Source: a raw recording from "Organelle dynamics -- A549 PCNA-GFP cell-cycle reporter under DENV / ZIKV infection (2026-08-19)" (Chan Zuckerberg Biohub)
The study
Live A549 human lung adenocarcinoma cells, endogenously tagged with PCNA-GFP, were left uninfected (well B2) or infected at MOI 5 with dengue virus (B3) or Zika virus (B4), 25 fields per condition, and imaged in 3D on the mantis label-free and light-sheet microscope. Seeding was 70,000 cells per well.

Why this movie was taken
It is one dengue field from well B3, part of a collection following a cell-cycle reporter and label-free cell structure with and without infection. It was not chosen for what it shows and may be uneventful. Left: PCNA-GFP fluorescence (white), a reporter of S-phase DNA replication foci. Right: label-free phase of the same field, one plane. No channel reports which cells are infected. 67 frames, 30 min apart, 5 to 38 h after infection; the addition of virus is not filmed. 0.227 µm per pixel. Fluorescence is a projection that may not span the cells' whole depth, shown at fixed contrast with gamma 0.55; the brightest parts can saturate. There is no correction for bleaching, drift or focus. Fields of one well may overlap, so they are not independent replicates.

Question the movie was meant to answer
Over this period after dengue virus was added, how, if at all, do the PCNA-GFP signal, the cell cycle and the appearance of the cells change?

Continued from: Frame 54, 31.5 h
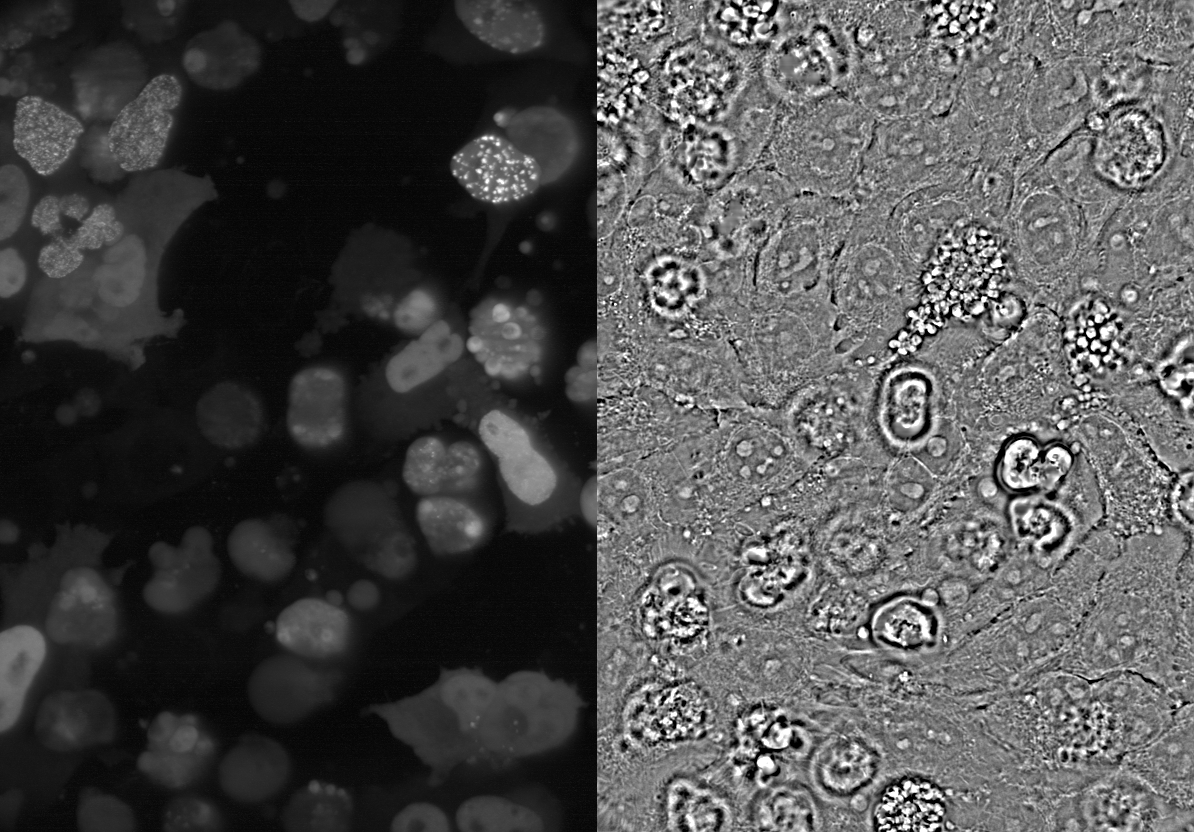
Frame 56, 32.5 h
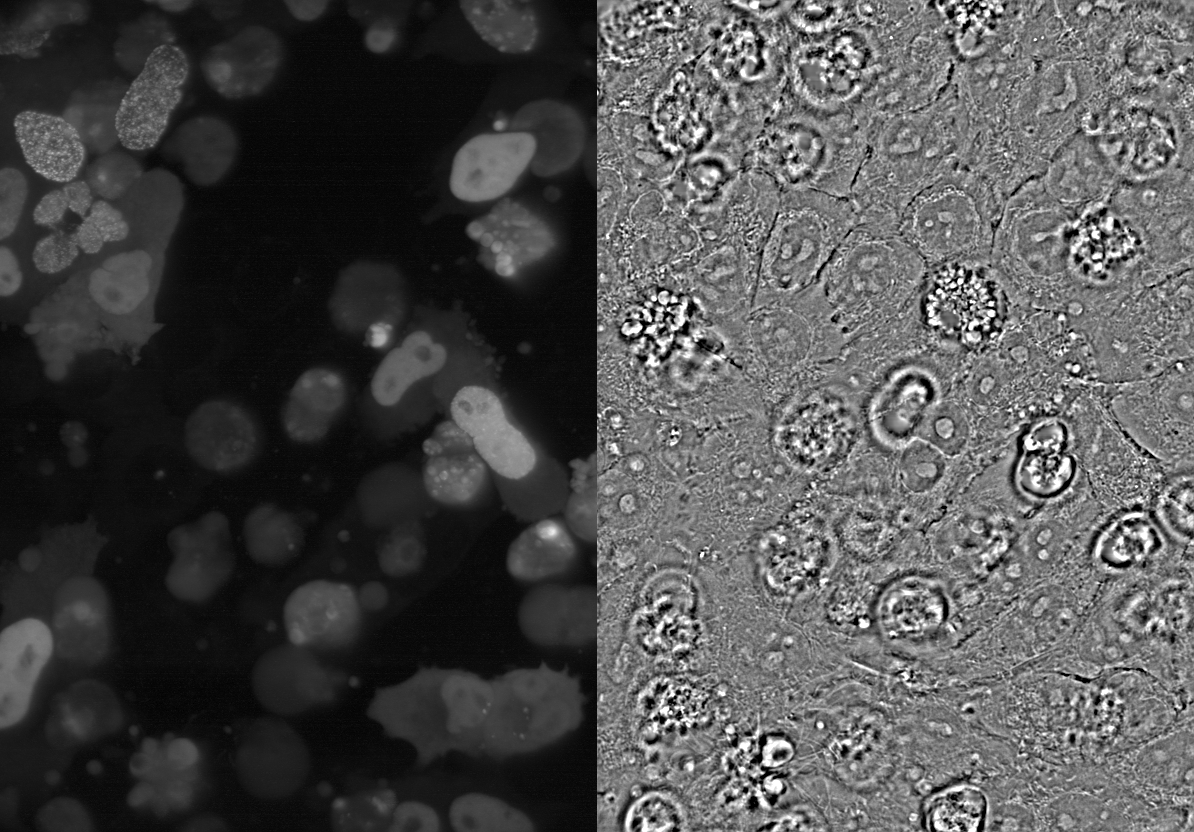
DNA replication still runs to completion in this heavily depleted PCNA-positive population, but slowly. The upper-right nucleus, whose PCNA was in large, bright foci at 31.5 h, keeps only scattered spots against a brighter nucleoplasm at 32 h and is smooth by 32.5 h. This confirms the late-S reading: its last forks finish and the clamps return to a free pool, probably in G2. It is the budded nucleus that first became punctate at 8.5–9 h, so its S phase lasted about 23.5 h, longer than the 14–19 h of uninfected nuclei. Slow forks or replication stress are possible, yet it passed through every stage. The upper-left nuclei, lobed one included, remain punctate. The bright peanut-shaped nucleus is the former bean-shaped one, smooth since 25 h and undivided; a slight graininess at 32.5 h is too faint to read, and a new S phase without division is unlikely.

The dying heart-shaped-nucleus cell rounds up by 32 h, and its nuclear remnant condenses into small, bright fragments beside a dim cell body, supporting apoptosis. Below it, one corpse appears to move away between 32 and 32.5 h, as detached cells do; at the bottom edge another's blebs merge into a smooth body, probably secondary necrosis.

I see no clear mitosis or new death, and nothing here separates dengue from other stress.

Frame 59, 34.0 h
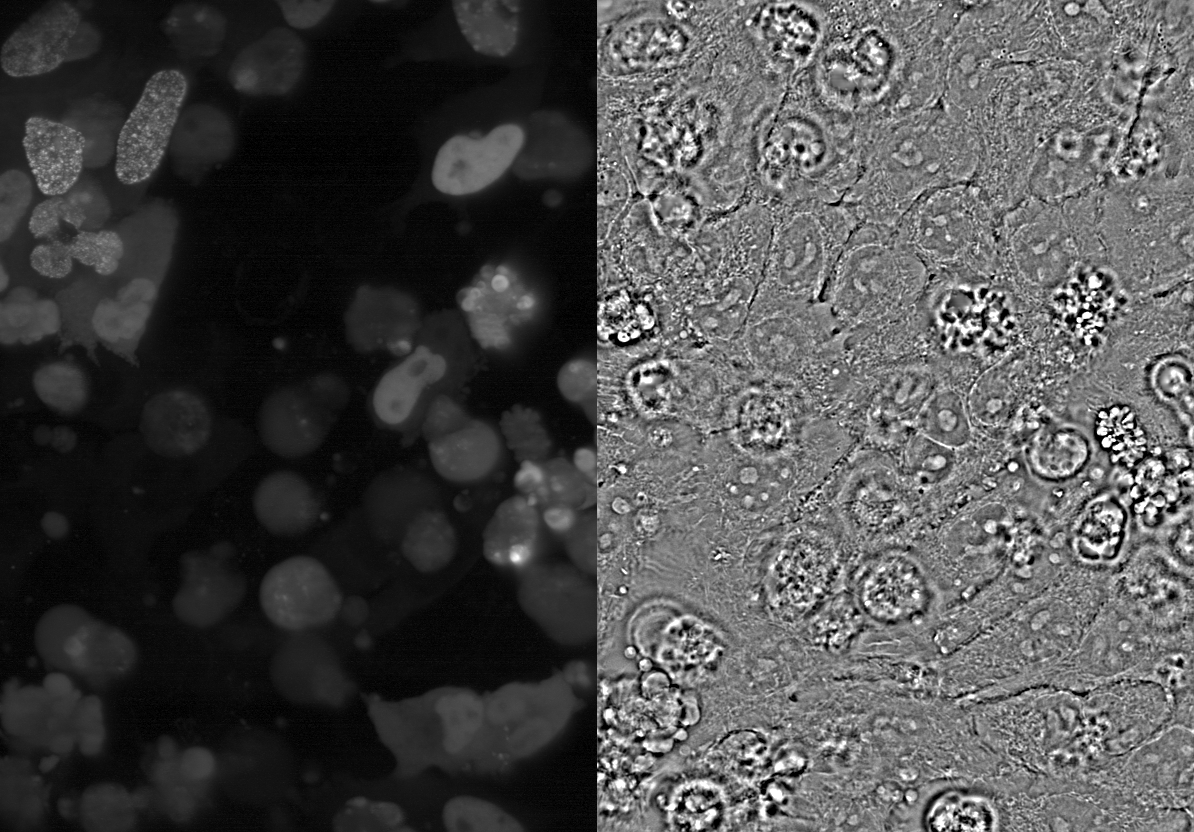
Apoptosis takes another cell, and quickly. The bright peanut-shaped nucleus, intact at 32.5 h, is shrunken and pinched into condensed bodies beside a mass of blebs by 33 h, and the cell is a cluster of fragments by 33.5 h. It had released its PCNA at 25 h without late clusters and never divided, so it is the fourth nucleus with a curtailed S phase to die, here after about 8 h. Its smaller smooth neighbour stays intact.

The left-edge nucleus that finished S phase at 30 h changes differently: it is smooth at 33 h, and by 33.5 h a large rounded body with dispersed PCNA replaces it, bearing big blebs at 34 h. No nucleus shrinks and no bright fragments form, so mitosis with post-mitotic blebbing, about 3.5 h after S phase, is likelier than death, though I see no plate.

The granular corpse near the peanut-shaped nucleus swells into a smooth two-lobed body by 33.5 h, probably secondary necrosis.

The upper-left nuclei keep replicating, while the upper-right nucleus is still smooth and undivided, too soon to call a G2 delay. PCNA-poor cells still form a flat sheet, so death is selective or uneven. Dengue remains unproven as the cause.

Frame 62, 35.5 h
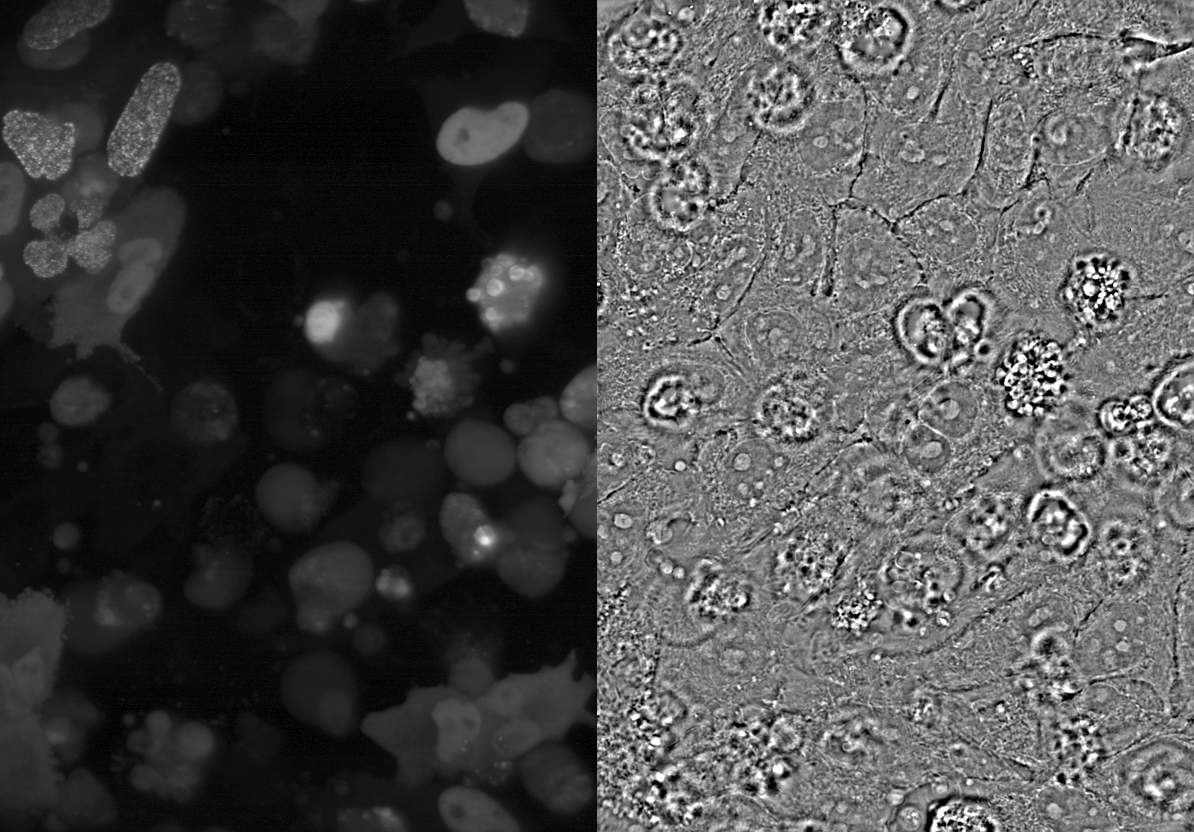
One more cell undergoes apoptosis while another completes what looks like division. Near the centre, the smooth nucleus with two nucleoli is intact at 34 h. By 34.5 h it has shrunk and its nucleoli are lost as the cell retracts on thin fibres; by 35 h it is a mass of blebs and fragments, fast enough for caspase-driven collapse.

At the lower left edge, by contrast, the blebbing body is spreading by 34.5 h, and by 35.5 h it is flat, with cytoplasmic PCNA and faint brighter nuclear shapes. Dead cells do not re-spread, so this supports mitosis with post-mitotic blebbing, although I cannot resolve the daughters clearly. It came from a nucleus that did form late clusters, so a completed S phase is still followed by division late in the movie.

The upper-left nuclei keep replicating, and the upper-right one stays smooth, 3 h after S phase. Beside the new death, an older corpse now holds one PCNA-bright ball, either a condensed remnant or an attached fragment. Dengue's role remains unproven.

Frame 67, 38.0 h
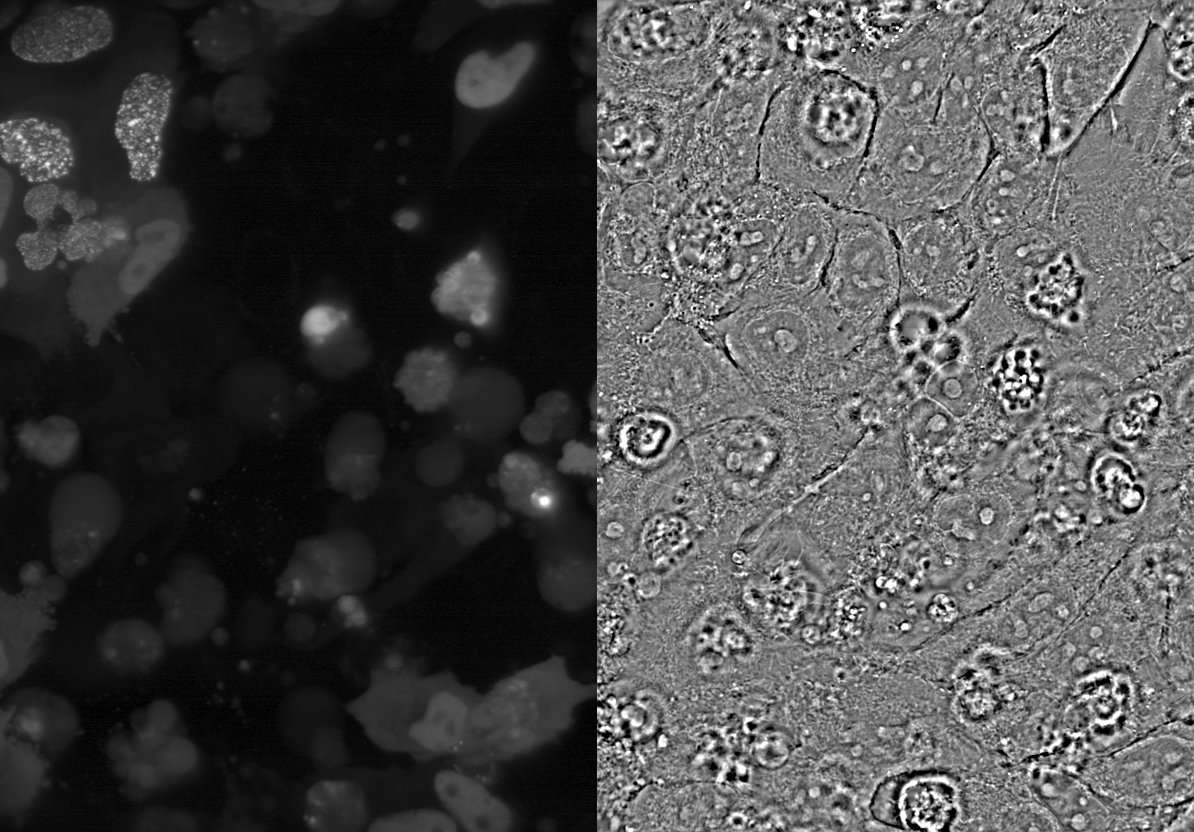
The surviving PCNA-positive cells are still copying DNA, and I see no clear new apoptosis or mitosis. In the two upper-left nuclei above the four-lobed one, PCNA gathers into brighter, coarser clusters from about 36.5 h, as in later S phase, 14 and 16 h after they began; that is within the range of uninfected cells. The four-lobed nucleus stays finely punctate. It is the lower lobed nucleus that began by 21.5 h, so its S phase has lasted at least 16.5 h without reaching the late pattern, perhaps slowed by abnormal DNA content or stress. The upper-right nucleus remains smooth and undivided 5.5 h after S phase, longer than the dividing cells here, but an uninfected nucleus waited at least 7.5 h, so a G2 delay cannot be claimed.

The most recent corpse keeps ring-like blebs, while its neighbour draws its blebs into a compact ball by 36.5 h. The mottling over the lower-right spread cell coincides with a blebbed body in phase, probably an overlying corpse.

Over the movie, PCNA-positive cells were depleted by apoptosis-like death without uniform cycle arrest, while a flat PCNA-poor sheet persisted. Three uninfected fields show little such death, so light alone is an unlikely cause; dengue is the likelier one, though density and well differ.

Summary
PCNA clamps DNA polymerase to its template, so its nuclear pattern reports replication: smooth outside S phase, punctate within it, dispersed through the cell in mitosis. At 5 h the A549 sheet is cycling asynchronously, and at least five cells finish mitosis by 7 h. Through 14 h, cells enter S phase, gather PCNA into large late clusters, release it and divide; three followed cells take about 1.5–2 h from the end of S phase to mitosis.

The first clear apoptosis-like death comes at 14.5–15 h, when nuclei shrink and fragment inside a blebbing cell. Deaths multiply from about 19 h and continue to about 35 h, each collapse taking roughly 30–60 min and striking cells with smooth or punctate PCNA. Some corpses then swell, probably in secondary necrosis.

Survivors keep cycling: labelled cells divide at about 20, 23.5, 26 and probably 33.5 h, and a PCNA-poor anaphase occurs at 27 h. By 38 h three nuclei still replicate at upper left and one waits after S phase, among corpses above a persistent flat sheet of PCNA-poor cells.

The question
The movie answers this partly. Intact PCNA-positive nuclei become scarce, replaced by dim, rounded or fragmented remains (compare 5, 23.5, 31.5 and 38 h). In phase, rough blebbing bodies rise from about 1% of the field until 17 h to 6% at 20 h and 8–12% from 29 h. A second dengue field, possibly overlapping, follows the same course, whereas three uninfected fields stay at or below about 1.2%, including those checked for S phase below. Light alone is therefore unlikely to explain the deaths, and dengue is the likelier cause; but the uninfected fields I compared closely are sparser and in another well, and no marker shows which cells are infected. S phase still starts and finishes, with late clusters then smooth PCNA at 22.5–23.5 h and 31.5–32.5 h, so there is no uniform arrest. Clear labelled mitoses become rarer late, but fewer labelled cells remain.

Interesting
1. Four central nuclei lose fine PCNA foci without ever forming late clusters, 8.5–11.5 h after S phase began (at 20, 25, 26.5 and 27 h). All four die undivided, 1.5 to 11 h later. Five uninfected nuclei followed take about 14–19 h and all form clusters, as do the dividing cells here whose S-phase end is clear. Replication may stop before completion in doomed, perhaps infected, cells. Confidence is moderate: the pattern is clear, its cause is not, and the four are neighbours. Test with EdU pulses, DNA content, γH2AX and viral antigen staining of the same cells.

2. S phase can also be long: one nucleus stays punctate for about 23.5 h, from 9 to 32.5 h, yet passes through every stage; a four-lobed one is still finely punctate after at least 16.5 h. Slow forks, extra DNA or replication stress could explain this. The durations are secure for these nuclei, but two cells do not show a dengue effect. Intervals from S phase to mitosis are about 1.5–3.5 h in seven dividing cells. The undivided 5.5 h of the 23.5 h nucleus is not clearly abnormal, since an uninfected nucleus waited at least 7.5 h. Track many cells in both wells, with cyclin B1 staining.

3. PCNA-bright cells seem to die preferentially while PCNA-poor neighbours persist. The tagged cells could be more sensitive to infection or light, or a clonal difference could be involved. Confidence is moderate: PCNA-poor deaths are harder to see, and at least one occurred. Compare death by GFP level in infected, uninfected and unilluminated wells, with viral antigen staining.

